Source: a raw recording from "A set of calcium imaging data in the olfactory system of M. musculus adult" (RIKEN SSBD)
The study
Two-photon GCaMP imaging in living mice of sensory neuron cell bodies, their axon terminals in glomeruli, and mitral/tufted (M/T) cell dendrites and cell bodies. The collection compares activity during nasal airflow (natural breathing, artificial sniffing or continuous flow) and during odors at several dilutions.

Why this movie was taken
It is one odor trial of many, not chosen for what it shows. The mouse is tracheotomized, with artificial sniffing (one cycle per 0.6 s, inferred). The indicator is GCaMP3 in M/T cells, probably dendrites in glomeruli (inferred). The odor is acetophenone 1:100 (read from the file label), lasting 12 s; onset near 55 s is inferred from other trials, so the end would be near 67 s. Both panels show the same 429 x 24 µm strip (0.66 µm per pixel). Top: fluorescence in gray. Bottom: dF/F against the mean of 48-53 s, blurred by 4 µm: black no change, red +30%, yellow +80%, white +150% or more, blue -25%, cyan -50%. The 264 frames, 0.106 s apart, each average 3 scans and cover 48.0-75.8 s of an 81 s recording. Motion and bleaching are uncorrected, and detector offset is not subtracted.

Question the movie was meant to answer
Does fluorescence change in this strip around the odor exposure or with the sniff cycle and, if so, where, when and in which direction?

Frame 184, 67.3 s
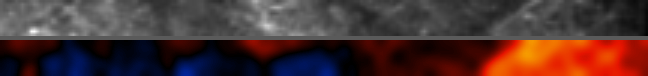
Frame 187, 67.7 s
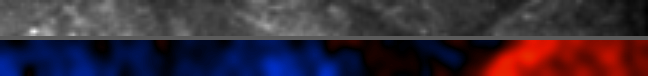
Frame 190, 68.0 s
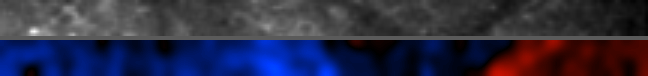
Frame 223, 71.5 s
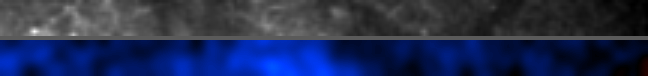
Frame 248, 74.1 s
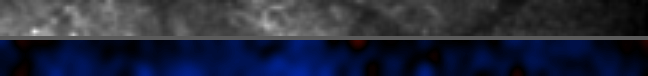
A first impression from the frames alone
Mean calcium and sniff rhythm of M/T dendrites are lost together after odor, then partly recover together. Frames: after the last high at 66.9-67.0 s, the next sniff high (due near 67.6 s) is missing. The middle core falls to about -20%, and its sniff swing drops to about a quarter of the pre-odor size. From about 70 s both begin to return; by the end the swing is about two thirds of pre-odor size and the core mean about -10%. Even the response to odor-free airflow disappears within about one cycle. Inference: part of resting fluorescence is airflow-driven activity that is briefly switched off. Candidates are sensory fatigue, presynaptic or periglomerular inhibition, or a brief change in real nasal flow when the odor valve closes. A bleaching trend does not recover.

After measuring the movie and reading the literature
Airflow rhythm in smell glomeruli weakens after odor
In all four trials examined from one mouse, when a 12-second odor stopped, a patch of the brain's first smell relay dropped below its resting glow and its response to each sniff of air shrank to about a quarter to two fifths for some three seconds, before partly returning.

Untested first: no blank-valve trial, nasal flow trace or sensory-terminal recording was available, so the cause is open. What follows comes from four acetophenone trials of one field.

Each artificial sniff of odor-free air makes the middle glomerular neuropil brighten and dim. Before odor the core swing has an amplitude near 9% of resting fluorescence. At odor end the core does not settle back to rest. Its last high is at 66.9 s, the next is absent, and soon after 68 s the mean is near -22% and the swing about one fifth of its earlier size. By 73-76 s the swing is about 60% and the mean about -15%. The dip and smaller swing occur in 4 of 4 trials.

The first reader was right about the event, with two corrections. The rhythm is weakened, not lost: in 4 of 4 trials a sniff-frequency oscillation remains well above other frequencies. And swing and mean recover only loosely together: in 2 of 4 trials the swing grows while the mean stays at its floor. Averaging and excerpting cannot create the change, though they hide full recovery.

Across core and flank the dip follows the pre-odor sniff swing in 4 of 4 trials (r 0.95-0.98; 0.67-0.79 after removing brightness and odor response). The strongest odor responder, on the right, has little absolute dip, although in percent it falls 8-15% in 3 of 4 trials. With the measured 0.5-s decay, pulsed sniff drive should hold the mean about 2.6-3.0 amplitudes above its undriven level; the dip at 69-72 s is 2.6-3.1. This suggests that part of resting fluorescence is airflow-driven activity turned down after odor.

Several measurements go against a simple version. The ratio falls to 1.9-2.5 at 71-73 s and ranges from 0.9 to 3.7 among regions other than the right. A quarter to two fifths of the core swing survives although the dip is full-sized, so some tonic fall or drift is needed. A supralinear indicator curve fitted before and during odor roughly predicts the small core swing, so the two losses are not independent; flank and left x 60-150 lose more swing than it allows, left x 0-60 less. Swing loss is uneven between flank and core in 3 of 4 trials, which argues weakly against reduced flow; persistence of period and phase does not.

The record names no paper; the likely source could not be read. The nearest paper opened, PMC4585128, shows reduced odor responses after long odor, attributed to the periphery. What may be new is a weakened response to odor-free air seconds after offset, matched in space by a below-rest dip. I rate it a repeatable new case of a known kind.

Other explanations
1. Tonic calcium fall plus nonlinear GCaMP3: unchanged sniff transients look smaller on lower calcium. For: one curve roughly gives the core swings. Against: flank and left x 60-150 lose more swing than it allows in 4 of 4 trials each; swing rises before the mean in 2 of 4. About 25% as main cause. 
2. Nasal flow weakened when the odor valve closed. For: no flow trace; all regions change at once; smaller flow would keep period and phase, so the persisting rhythm does not exclude it. Against: loss is smaller in flank than core in 3 of 4 trials (difference intervals 0.05 to 0.30; in 1_1 -0.02 to 0.19 includes zero), and recovery is gradual. Nonlinear responses could make uniform flow loss uneven. About 15%. 
3. Bleaching, depth shift or blood absorption. Against: partial recovery, match to sniff amplitude, 4 of 4 repeats, lateral shift 0.2-0.5 px; a multiplicative loss would not shrink relative swing. For a contribution: the right region declines late and does not recover, with pre-odor trend -1.02, -0.23, +0.42, -0.55%/s; depth was not measurable. About 5% as main cause. 
4. Lateral inhibition outlasting the strongly active right glomerulus. For: left x 60-150 goes negative already during odor in the main movie's colour panel. Against: the core is excited until offset. Not excluded; compatible with the main explanation as its mechanism.

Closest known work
Nearest opened: PMC4585128 (opened passages): GCaMP2 in mitral/tufted and excitatory juxtaglomerular cells; 30 s odor reduces later odor responses for minutes, attributed to peripheral adaptation. Same: reduced drive after long odor. Left as new: the response to odor-free airflow, within seconds of offset, with a below-rest dip that follows its spatial profile. 
PMC8059884 (opened passages): suppressive MT calcium responses usually accompany glutamate falling below baseline. Same: loss of ongoing drive. Differs: measured during odor and to 0.5 s after. 
PMC7198493 (opened passages): mechanical puffs drive sensory neurons; OMP-knockout neurons are silenced by repeated stimuli. Differs: mostly knockout, recorded neurons rather than bulb. 
PMC7378796 (opened passages): sniff-locking of receptor and projection neurons; no post-odor loss in passages seen. 
PMC4219419 (opened passages) and PMC8275716 (opened, no match): no such result found. 
Patterson 2013 (PMC3761593, afterimage) and Lecoq 2009 (PMC6666444): not open; both may contain related data.

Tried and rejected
Saturation, duplicate frames, lateral motion and display scaling do not explain it. Averaging of 3 scans (0.106 s against a 0.6-s cycle) and 4-um blur act equally before and after odor, so cannot create a change in swing; the excerpt ends at 75.8 of 81 s, so full recovery is unseen. Detector offset and bleaching were not corrected: percentages are approximate, amplitude ratios are not offset-dependent. Dip as scaled odor response: rejected across the strip (r -0.42 to 0.19), though r is 0.85-0.92 within core plus flank, where maps covary. Pure brightness scaling: weak in core plus flank (partial r -0.51 to 0.30), but brightness carries weight across the whole strip (beta 0.45-0.71). Complete rhythm loss: rejected. A fixed dip/amplitude ratio for all regions: rejected. Indicator nonlinearity alone: weakened, not rejected.

